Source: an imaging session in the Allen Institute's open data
# What the visual cortex of a running mouse does between pictures

In this mouse, the visual cortex stayed busy between pictures. Of the excitatory cells that followed a stream of familiar photographs, 43% fired most while the screen was blank. Many were selective: a cell would stay quiet while one particular photograph was on, then peak a third of a second or more after it had gone. When a flash was skipped, such cells carried on, and the population often still told which picture had come last.

All of this depended on the animal's state. The mouse had no task and no reward, yet it ran for nine tenths of the hour. In the few minutes when it stood still, the cortex lost much of its picture code, although the eye stayed open. And the most tightly knit group of cells turned out to be following movements of the eye.

## The circuit and the experiment

Primary visual cortex (V1) receives the retina's signals through the thalamus and passes them to higher areas, including the neighbouring lateromedial area (LM). Excitatory cells carry this traffic. Local inhibitory cells, which were not visible here, help decide when they may fire.

The mouse, a five-month-old male, made the calcium indicator GCaMP6f in its excitatory cells. Its head was fixed under the microscope, and it was free to run on a disc. Four depths in each area, from 75 to 367 µm, were imaged together about 11 times a second. They yielded 524 cells, 325 in V1 and 199 in LM, after discounting 42 probable duplicates. "Firing" below means activity inferred from calcium, which misses many single spikes.

The mouse had been trained to lick when a repeating picture changed, and had seen the same eight pictures in 34 earlier sessions. This was its first passive session, with the spout withdrawn. Pictures appeared for 250 ms, separated by 500 ms of grey. In an hour the picture changed 356 times, and 187 flashes were omitted. Five minutes of grey came before and after, and ten repeats of a short film ended the session. All measurements below come from this one session; other work and guesses are marked as such.

## 1. Three sets of cells divide up the cycle

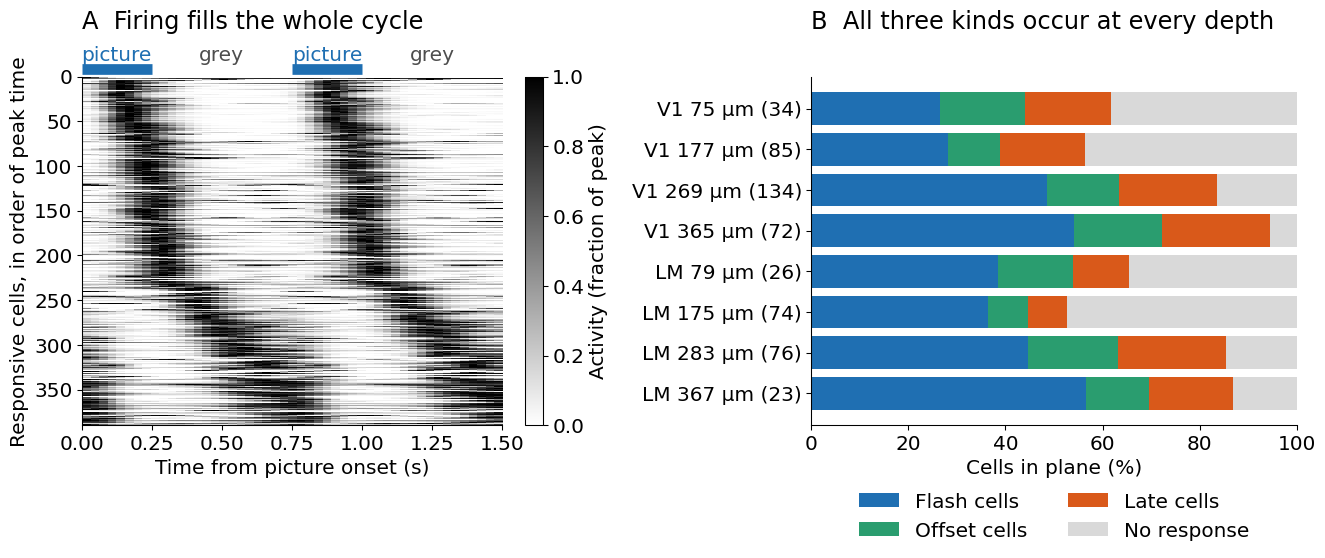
In panel A, each row is one cell responding to its best picture, ordered on half the trials and shown on the other half. In all, 390 cells (74%) followed the flash rhythm or distinguished the pictures. Allowing 80 ms for the signal to arrive, they can be sorted by the third of the cycle in which they fired most. There were 221 **flash cells**, which peaked with the picture, 75 **offset cells**, which peaked in the first half of the grey, and 94 **late cells**, which peaked in its second half.

The line between picture and grey was reproducible: 88% of cells fell on the same side in separate halves of the trials. Offset and late cells shade into one another. All three kinds occurred in every plane, with no reliable difference in their mix (panel B, cell counts in brackets). Summed over all cells, activity during the grey ran at about three quarters of its level during the picture.

Flash cells behaved as expected. They were sharply tuned, with 68% reaching half their maximum for only one picture. They answered the first flash of their best picture about 1.2 times as strongly as later repeats.

A probable reason for the alternation is that each flash excites a few cells and, through inhibitory neurons, holds down many others. Offset cells would respond to the picture's disappearance, and late cells would emerge as inhibition wanes.

## 2. Late cells carry a trace of the last picture

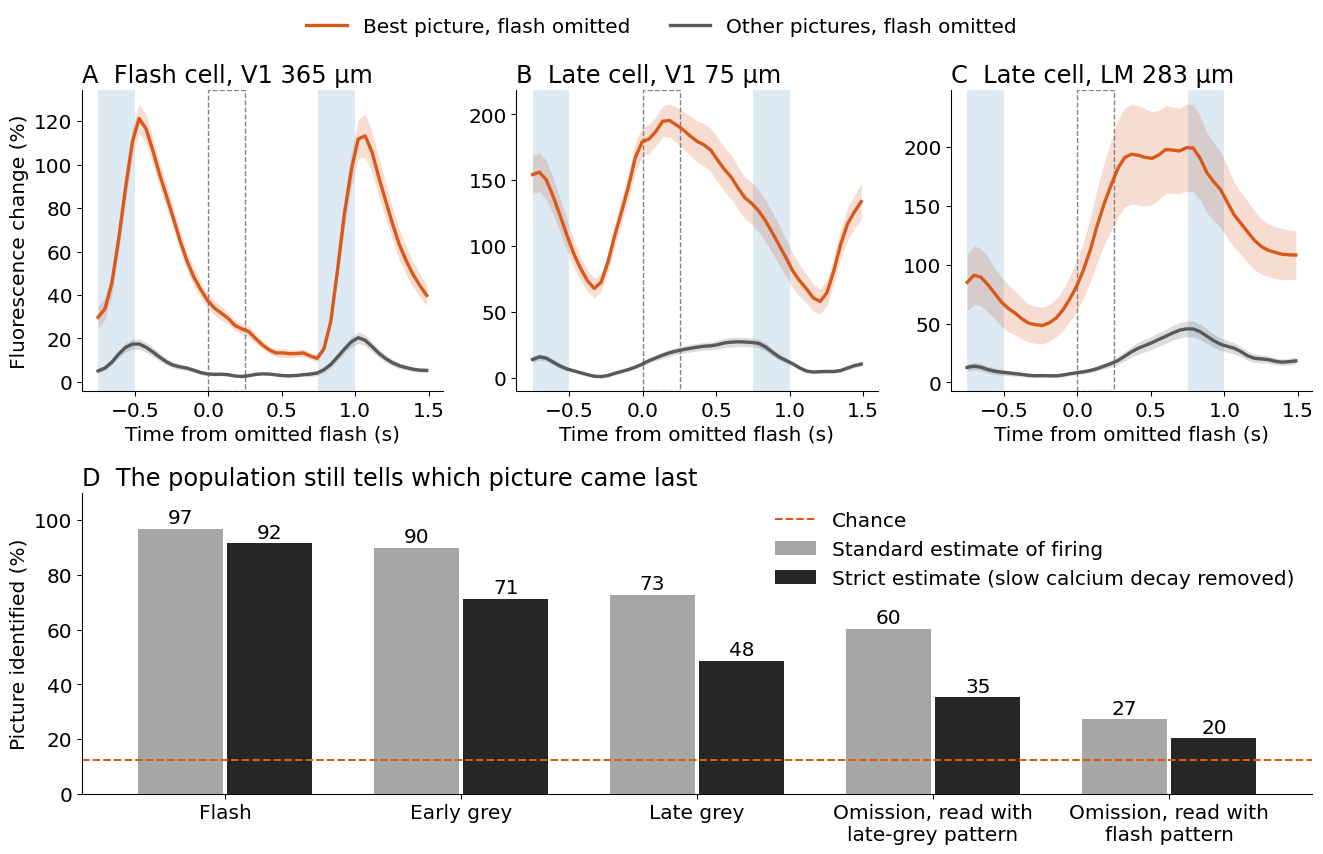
The upper panels show three strong examples. Blue bands mark flashes and the dashed box marks an omitted one. The flash cell fades once its picture has gone. The two late cells dim during the picture and brighten afterwards, mainly after one picture of the eight.

Of the 94 late cells, 64 distinguished the pictures during the grey. On trials not used to choose their best picture, they fired a median 4.9 times as much after it as after the others. During omissions, 0.6 to 1.3 s after the last picture had vanished, 52 of the 64 still favoured it over the average of the others. For about half, it remained the best of all eight.

The indicator glows on after firing stops, and so could imitate a memory. But a glow can only fade, and in 63 of these 64 cells fluorescence was rising through the late grey after the best picture. The glow does inflate population figures, so panel D also gives a strict estimate that discounts any decay with a time constant of up to a second.

A readout of the whole population, tested on trials it had not seen, named the picture on 97% of flashes (92% on the strict estimate). It succeeded in 73% of late grey periods (strict, 48%) and 60% of omissions (strict, 35%). Chance is 12.5%, and shuffled labels rarely exceeded 21%. Running, pupil, gaze and brain movement together gave only 14%.

The trace did not look like a replay of the expected picture. The pattern evoked by the flashes themselves identified only 20 to 27% of omissions. Flash cells did retain some information in the grey, but much of it vanished on the strict estimate and may be glow.

One flash was enough to lay down most of the trace. After the first flash of their best picture, selective late cells already gave 80 to 90% of the response they gave after later repeats, and from the second flash on there was no further growth. My guess is a neural afterimage: a picture adapts parts of the visual pathway, so that uniform grey briefly acts as a faint negative of it. Rebound from picture-specific inhibition would also fit. Neither requires the mouse to be remembering anything.

This result differs from a large electrode study of the same task, which could not identify the picture during omissions and found that cells suppressed by pictures were unselective (Science Advances 2025, PMC12094227). That study read activity in 50 ms slices, whereas the readout here pools the whole omission. Calcium imaging also favours cells that fire in strong bursts. Both may explain part of the difference.

## 3. Omission responses are mostly late firing left uninterrupted

Thirty-nine cells (7%) fired reliably more during an omission than in the preceding ordinary cycle, typically about three times as much. Thirty-four of these **omission cells** were late cells. They were commonest in LM at 283 µm, where they made up 14 of 76 cells, scattered among the others. About 110 µm higher in the same area there were none among 74.

Their activity began to climb about 0.3 s before the flash was due, when nothing unusual had yet happened. It had reached two thirds of its average omission level by the due time and peaked half a second later. A real flash cut it to about a tenth of that level. The mouse did not measurably change speed during omissions, and the response survived when omissions near eye movements were left out.

These cells also fired during the final five minutes of grey, when there was no rhythm to violate. The film, which has no blank intervals, reduced the median cell to 22% of that rate. They behave like cells that pictures suppress and that rebound on release. Steady grey alone is not enough to explain them, since late-session omissions drove them about four times as hard. A rebound would produce that excess, but so would an added surprise signal.

Other work suggests a circuit. Inhibitory VIP cells, which can free excitatory cells by silencing other inhibitory cells, are suppressed by familiar pictures and ramp up during omissions (eLife 2020, PMC7043888). Similar ramps occur in naive mice and with irregular timing, which argues against their being predictions (Science Advances 2026, PMC13496207). A shared release from inhibition, acting on picture-specific after-effects, would account for both the timing and the selectivity seen here. That combination is a hypothesis.

## 4. The picture code fades at rest

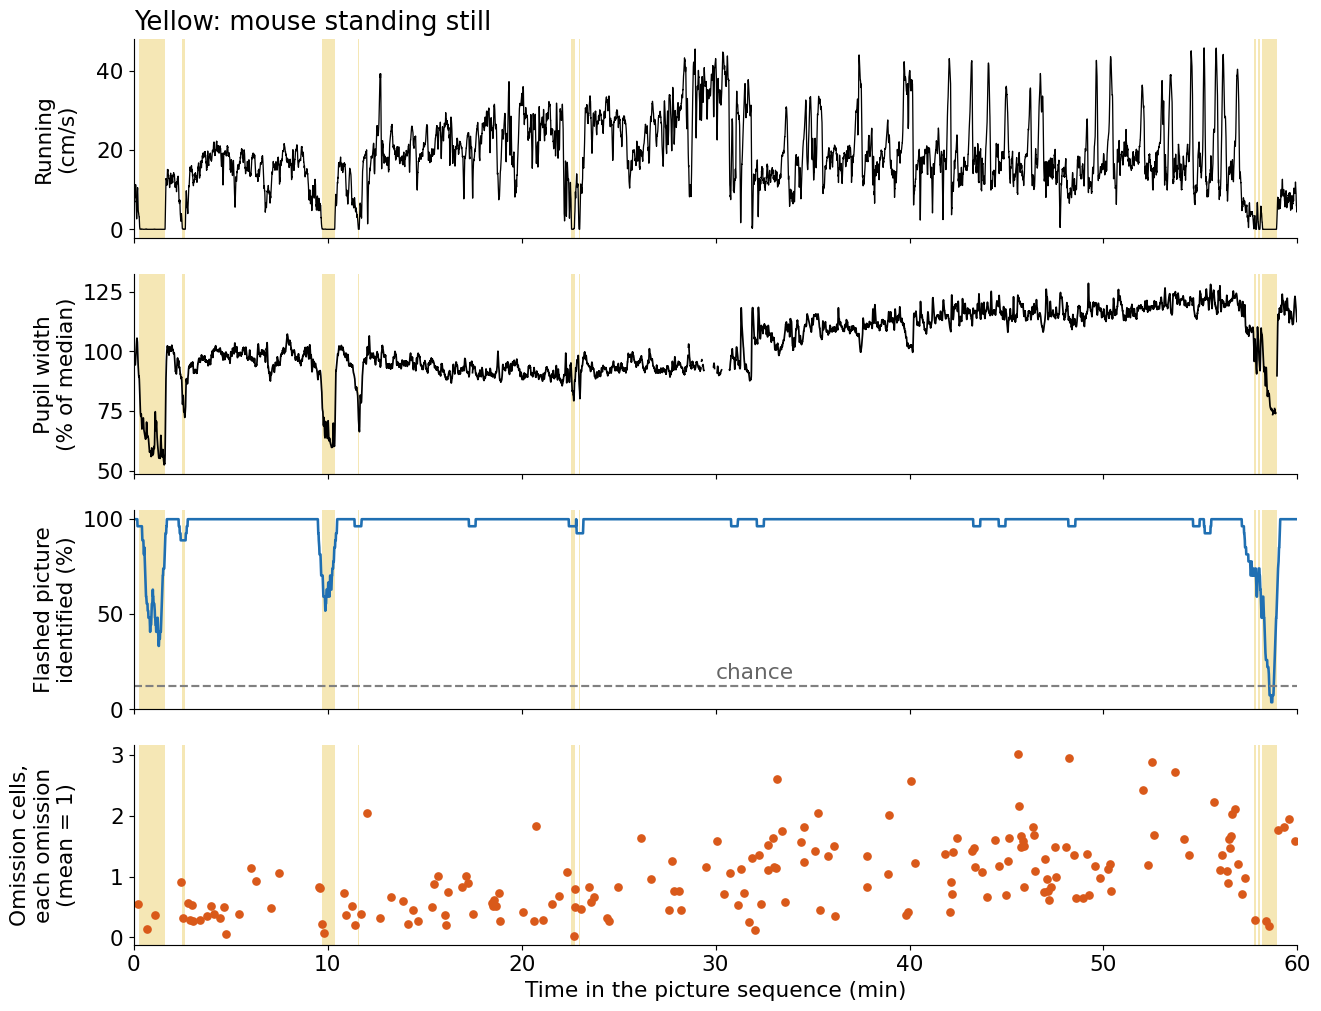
While the mouse ran, the population identified 99.8% of flashed pictures. During the 316 flashes when it stood still, the figure was 59%. The blue trace dips at each of the three long rests and recovers when running resumes. In the last rest, accuracy averaged 24% and briefly fell to chance. Speed mattered little, for even a walk of 1 to 5 cm/s gave 96%. The loss was gradual: accuracy was still 83% in the first three seconds of a stop, and below 50% after fifteen.

The median flash cell kept 44% of its running response at rest, and the median late cell kept 27%. The code had weakened and was not simply different: a readout built from slow and resting periods managed only 60%, against 99% from an equal amount of running.

The eye stayed open. Its visible area shrank by 5 to 14%, and a similar narrowing during a fast run left the code intact. Gaze shifted vertically at rest, but running flashes with a similar gaze still gave 98%.

The three long rests were not alike. Compared with nearby running, the diffuse signal from the axons and dendrites around the deeper cells kept about 90% of its flash response in the first rest, half in the second and only a quarter in the last. In the first, input was probably still arriving but less often bringing the selective cells to threshold. In the last, the whole local network had largely stopped following the flashes, and the input itself may have weakened.

Running is known to enhance responses in mouse V1, though how much of this comes from release of inhibition is disputed (eLife 2016, PMC5030095). Here the pupil narrowed by about a quarter at rest, so stillness cannot be separated from low arousal. The rests also total only four minutes.

## 5. Preferences hold while late firing grows

About 32 minutes in, the pupil widened abruptly. It averaged 21% wider thereafter, although the mouse ran slightly more slowly (19 against 21 cm/s). Comparing running periods before and after, omission responses grew in 30 of the 39 omission cells, by a median factor of 2.3 (bottom row of the figure above). Late cells' firing in ordinary gaps grew 1.7-fold. The median flash cell was unchanged, at 0.97.

The growth was gradual and had begun before the pupil widened. Pupil size and elapsed time accounted for it equally well, so arousal and accumulated exposure both remain candidates. In favour of arousal, the three omissions during the last rest drew almost nothing, and the next four drew strong responses again. Against a change confined to late firing, flash cells in LM at 283 µm also grew, 1.6-fold.

What each cell preferred changed much less. Among selective flash cells, 75% kept the same best picture between the early and late periods, compared with 84% between interleaved sets of trials. For selective late cells the figures were 67% and 73%. A readout built on the early period still identified 99% of later flashes during running.

Yet 49% of these flash cells changed their response strength more than twofold, up or down, against 22% between interleaved sets. Much of this may be drift in focus. Responses rose and fell with each cell's resting brightness (correlation 0.5), and faded most in the two top planes. Drift is a poor explanation for the omission cells, which grew in every plane that held them without brightening on average.

Stable connections probably set which picture a cell prefers. My guess is that late firing, with no picture on the screen to drive it, is especially sensitive to slow changes in the animal's state.

## 6. The tightest group of cells follows the eye

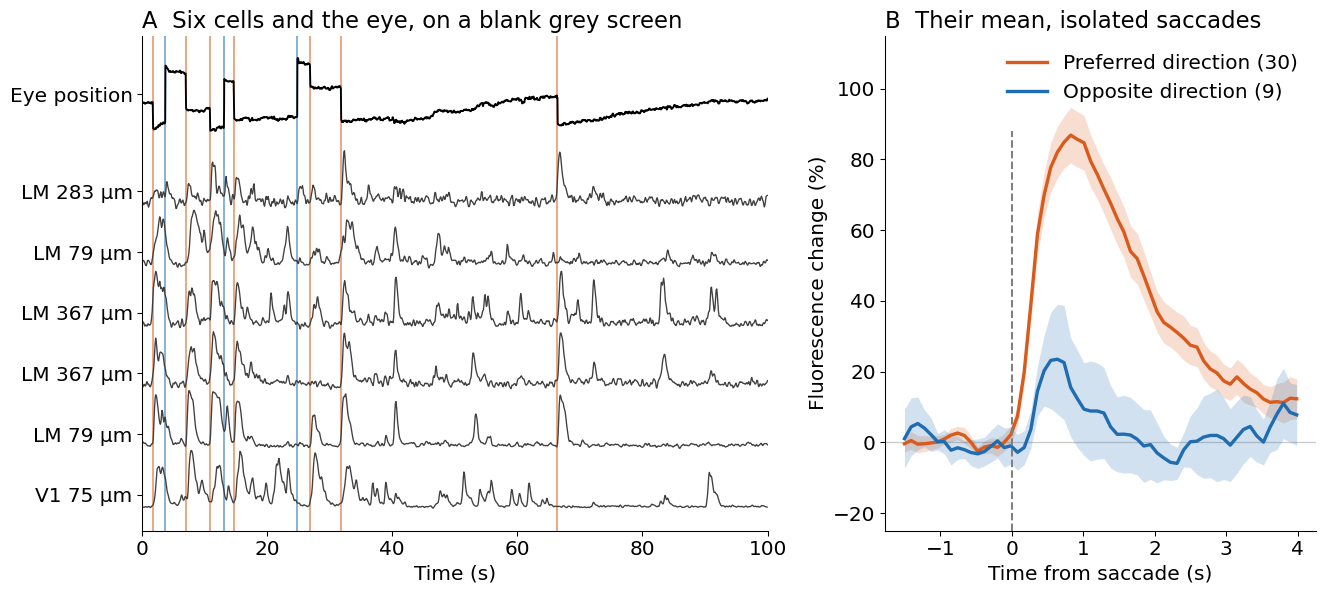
During running, cells shared little variability. With picture, speed, pupil and gaze accounted for, the average correlation between two cells was 0.004, and the largest shared pattern held 1.5% of the variance. Strong partnerships were rare but real. Of about 135,000 pairs, 264 correlated above 0.2, roughly ten times the number expected by chance, and 103 of them linked V1 with LM. In 57% of strong pairs both cells preferred the same picture. That says little about wiring, because about half of chance pairs did too: sharply tuned cells vary mainly when their own picture is shown.

The tightest group was six cells, five in LM and one in V1, spread over four planes, with pairwise correlations of up to 0.57. They burst together 110 times. Eighty percent of those bursts came with or just after a saccade, a rapid eye movement, in one particular horizontal direction (orange lines). Chance would give 4%.

The group needed no picture. On blank grey it answered 38 of 43 saccades in that direction, and its fluorescence stayed above half its peak until one to two seconds afterwards. Opposite saccades (blue) gave only a small, brief rise. Panel B shows saccades on grey with no other in the preceding three seconds. Saccades tended to come as the mouse slowed, but neither sudden slowing nor jolts of the brain activated the group when the eye stayed still.

Across the population, 60 cells (11%) increased their firing after saccades. Where the eye came to rest mattered too. In 81 of 209 selective flash cells, the response to the best picture varied with horizontal gaze, with about equal numbers favouring each side. That is expected when a picture slides across small receptive fields. Some apparent noise in this cortex is thus a response to the animal's own eye movements.

Mouse V1 is known to receive a direction-specific, non-visual saccade signal from the pulvinar nucleus of the thalamus (Miura and Scanziani, Nature 2022, PMC9534749). That could be the source here. But the long duration also fits a visual cause, such as the edge of the screen shifting on the retina. The group answered only 6 of 27 such saccades during the film, so what is on the screen clearly matters.

## 7. Unresponsive cells lie mostly near the surface

Of 133 cells that responded neither to pictures nor to omissions, 45 responded reliably to the film. That left 88 cells with no detectable response to anything shown: 17% of the total, or 13 to 22% depending on how small a response is counted. They made up 30% of cells in the planes above 200 µm and 8% of those below.

These cells were alive. Their largest calcium transients were nearly as big as those of responsive cells, about 20 against 24 times the noise. They simply fired seldom, with a median of 0.7 events a minute against 3.9. Eight of them responded to saccades.

The contrast with depth was steep in V1. At 365 µm, 94% of cells responded to the pictures, the median cell produced 13 events a minute, and those 72 cells alone identified 94% of flashes. At 177 µm, 56% responded, the median rate was 1.2 a minute, and 85 cells identified only 47%.

The upper planes were somewhat noisier and drifted more, and quiet cells are probably harder to find at depth, so the gradient may be exaggerated. Still, the film recruited a third of the cells that the pictures missed. Many quiet upper-layer cells are probably narrowly tuned to features that eight photographs and 30 seconds of film never supplied.

